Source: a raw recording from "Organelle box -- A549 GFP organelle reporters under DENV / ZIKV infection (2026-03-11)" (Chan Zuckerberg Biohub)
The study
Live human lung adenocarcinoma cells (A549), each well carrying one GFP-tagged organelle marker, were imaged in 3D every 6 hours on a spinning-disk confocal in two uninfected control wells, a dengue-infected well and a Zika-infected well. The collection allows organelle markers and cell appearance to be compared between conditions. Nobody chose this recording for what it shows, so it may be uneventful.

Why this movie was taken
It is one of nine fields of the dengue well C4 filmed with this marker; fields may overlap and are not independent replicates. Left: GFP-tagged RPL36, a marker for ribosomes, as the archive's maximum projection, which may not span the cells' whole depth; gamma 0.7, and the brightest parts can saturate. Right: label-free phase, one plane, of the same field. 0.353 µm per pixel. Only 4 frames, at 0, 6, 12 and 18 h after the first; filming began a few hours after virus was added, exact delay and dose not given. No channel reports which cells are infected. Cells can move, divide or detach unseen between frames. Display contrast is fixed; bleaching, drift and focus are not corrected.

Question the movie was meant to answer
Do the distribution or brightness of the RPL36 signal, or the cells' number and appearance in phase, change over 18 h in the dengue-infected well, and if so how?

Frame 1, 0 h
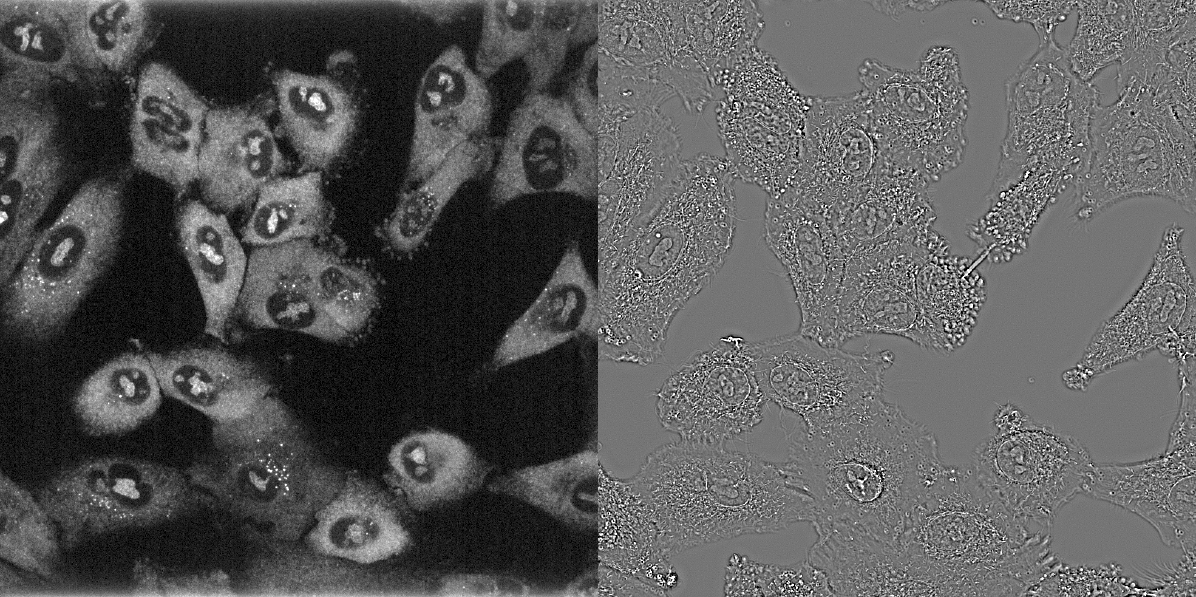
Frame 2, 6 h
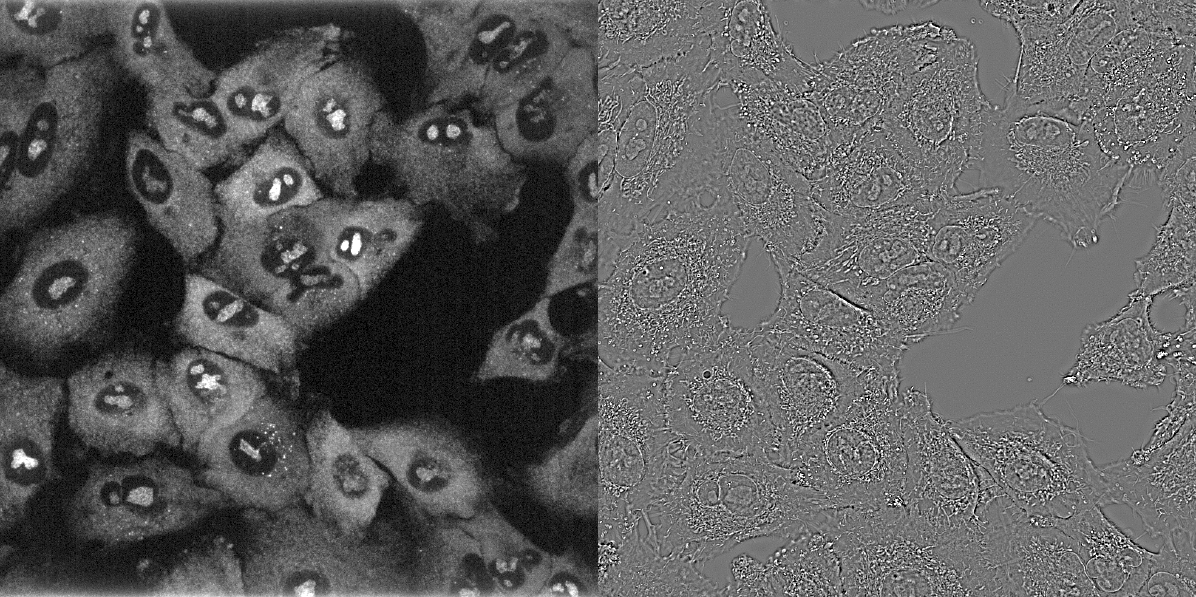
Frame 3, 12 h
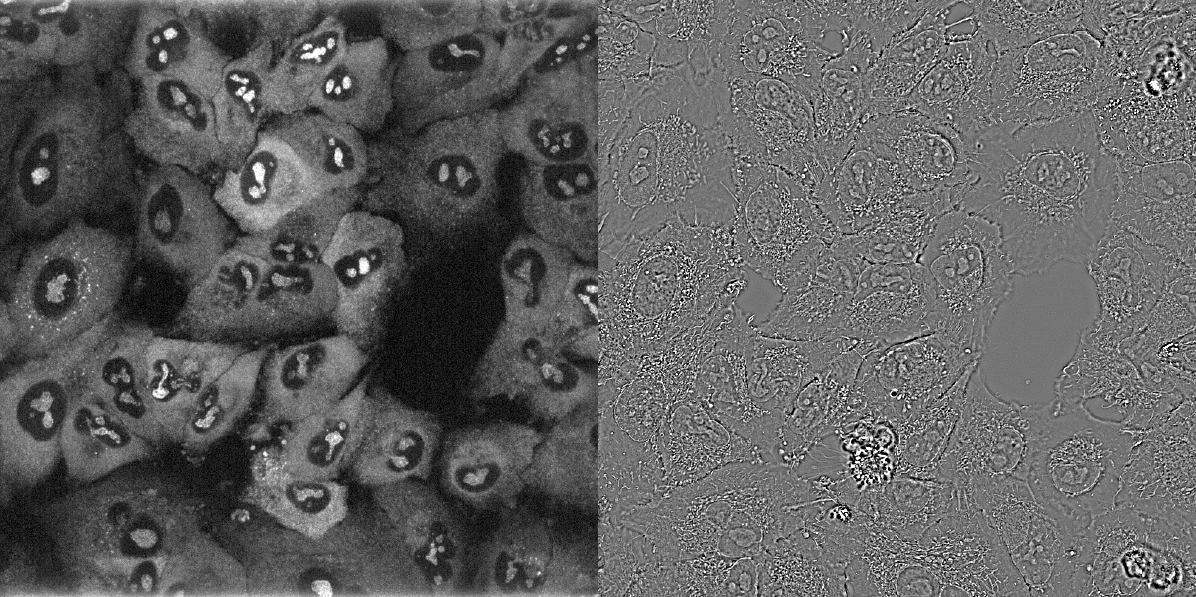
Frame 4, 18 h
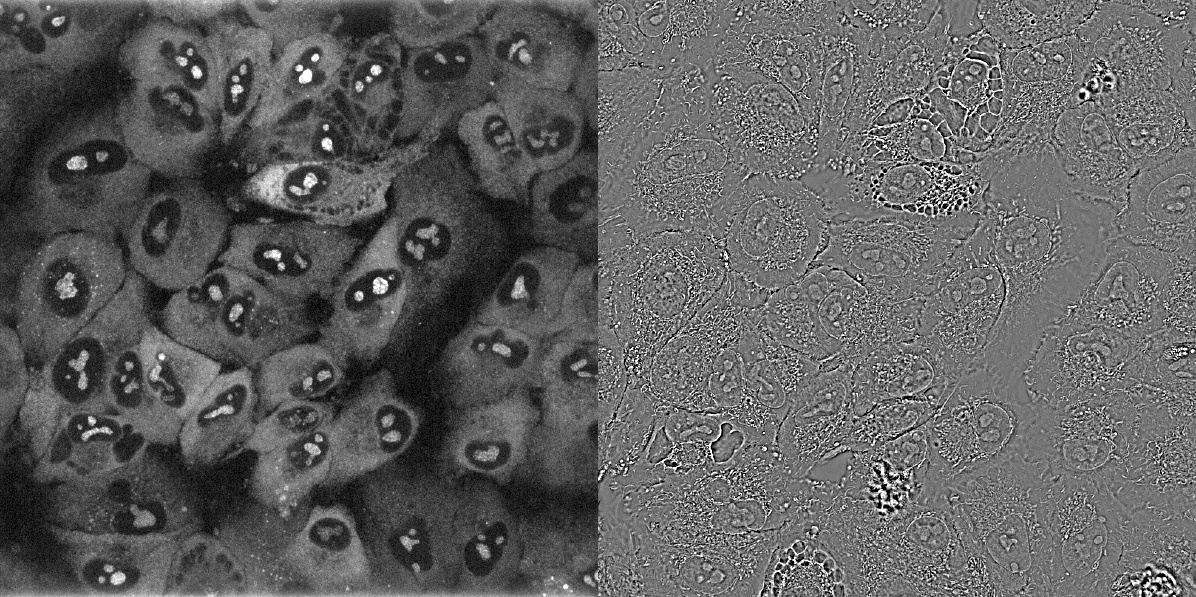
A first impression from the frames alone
Large RPL36-excluding vacuoles appear within 6 h in a few cells while neighbours stay normal. Seen: at 18 h five cells hold phase-outlined vacuoles, some larger than 10 µm and pressed into polygons, so that RPL36-bearing cytoplasm is reduced to septa. Cytoplasm in the same places looked granular and unvacuolated at 12 h. Visible nuclei in these cells keep bright nucleoli, so nucleolar RPL36 is not visibly lost when the cytoplasm changes. Known: flavivirus-induced ER swelling and macropinosome-derived vacuolation (methuosis) can both produce large vacuoles. Inference: a threshold-like response in a subset of cells, perhaps from uneven infection. Dengue is not established as the cause.

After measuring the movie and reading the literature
Giant ribosome-free vacuoles in five dengue-well cells
In one dengue-well field, five of about 41 lung cells hold clear, ribosome-poor compartments up to about 14 µm long that were not seen 6 h earlier; two other fields of that well lack such large ones, and the counts are too small to show that the virus is the cause.

What cannot be shown comes first. No channel marks infected cells, so the link to dengue is untested, and the one comparison available does not establish it: large vacuoles occur in 5 of about 138 dengue-well cells and 0 of about 54 uninfected cells (p=0.32). All five are in one of three dengue fields, the one selected for this finding, and three of them adjoin.

The observation itself is real. At 18 h, 5 of about 41 cells in this field (nuclei counted by eye) contain clear compartments with bright phase rims that are also dark in the RPL36 image. Eight hand-outlined vacuoles measured 4.9 to 13.9 µm in longest diameter, four above 10 µm, with ribosomal signal 0.29-0.56 of the surround. In the upper pair they are packed into polygons; the lower-left cell has two large smooth ones; the other two cells have rings of smaller ones. Nucleoli look bright in the four cells whose nuclei are in view. At 6 and 12 h the same places are granular and evenly labelled. A maximum projection could hide small vacuoles at 12 h, and matching of cells is plausible rather than proven; it could not produce a dark hole with a phase rim. The GFP channel alone is not specific: uninfected cells also contain rounded RPL36-dark bodies, up to about 9 µm, but without bright rims, probably nuclear lobes or micronuclei.

Elsewhere, the Zika field has about 4 of 54 cells with large smooth compartments at 18 h (p=0.12 against controls). The two other dengue fields have one mildly vacuolated cell each, not vacuolated at 12 h. The controls are sparser, so crowding is a live alternative, although one dense dengue field is nearly free of vacuoles. My automated detectors failed or were nonspecific.

The best single account, at about even odds, is flavivirus-associated vacuolation, perhaps swollen endoplasmic reticulum, as established for Zika in other human cells and suggested for one dengue isolate in glioblastoma cells. Late culture stress is the main rival cause; macropinocytic vacuoles, which A549 cells form under a drug, are the main rival origin. Ribosome exclusion cannot distinguish these, because any fluid compartment is dark. The 'threshold-like' response is not shown: frames 6 h apart cannot separate an abrupt change from steady growth.

The record contains no findings and no paper was found. If the virus is the cause, what is new is dengue, A549 and the live ribosome marker; the phenomenon is known. Viral antigen, ER and LAMP1 staining of the same cells, dextran in the medium, and blinded counts in every field at matched density would decide it.

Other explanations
CAUSE. 1) Culture stress, crowding, phototoxicity or spontaneous vacuolation, unrelated to virus, about 35 %. For: late; counts do not separate wells; controls sparser (coverage 0.68 and 0.80 against 0.82-0.985). Against: dense DENV_8 (0.966) has only one mild cell. 2) Bystander effect of dying neighbours or cytokines, about 12 %. For: three cells adjoin, debris at 12-18 h, TNF-linked vacuolation in dengue-exposed blood. Against: two cells lie elsewhere and most neighbours are normal. 3) Gaps, nuclear lobes, projection or focus artefact, under 3 % for the five cells: they have bright phase rims and lie in GFP-positive cells; the control bodies without rims show that the GFP channel alone would mislead. ORIGIN. 4) Macropinosome or endolysosomal vacuoles (methuosis-like) instead of ER, about 40 %: A549 do this under a drug; clear lumens and lobed outlines fit; RPL36 exclusion cannot tell them from ER. ONSET. 5) Small vacuoles already present at 12 h but hidden in the projection or outside the phase plane: not excluded.

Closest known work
Nearest opened: PMC6971992 (passages), review: Zika makes extensive ER-derived vacuoles by time-lapse and EM, then paraptosis-like death, citing Monel et al. 2017. Same: large vacuoles, flavivirus. Differs: Zika, other cells, no ribosome marker. PMC5470047 (Monel 2017): could not be opened; known only through citing papers. PMC9555206 (passages): 88 % of Zika-infected neural progenitors vacuole-positive. PMC7508361 (passages): Zika in myoblasts, vacuolation; says generality of paraptosis is unclear. PMC10476378 (passages): DENV3 in glioblastoma, vacuolised cells and hypertrophic ER by EM, isolate-dependent; other cells. PMC8121593 (passages): dengue vacuolates blood monocytes at 24 h (82.5 against 24 %), tied to TNF. PMC9267113 (passages): drug-induced methuosis in A549, no virus. Left as new, if the virus is the cause: dengue, A549, live ribosome marker and cell-by-cell timing.

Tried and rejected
Enclosed-hole detector: failed its positive control. Ridge detector: nonspecific. Threshold holes: merge with nuclei and gaps. Point sampling: some points mislabelled, unused. Contour flooding: leaked. Automatic nuclear count: misses many nuclei, replaced by counting by eye. Corrected on re-check: the earlier statement that uninfected fields show no GFP holes was wrong; they show rimless ones. Virus-cause probability lowered from 65 to 50 % after the counts. DENV_5, ZIKV_6 and two control fields could not be opened (limit of 5).

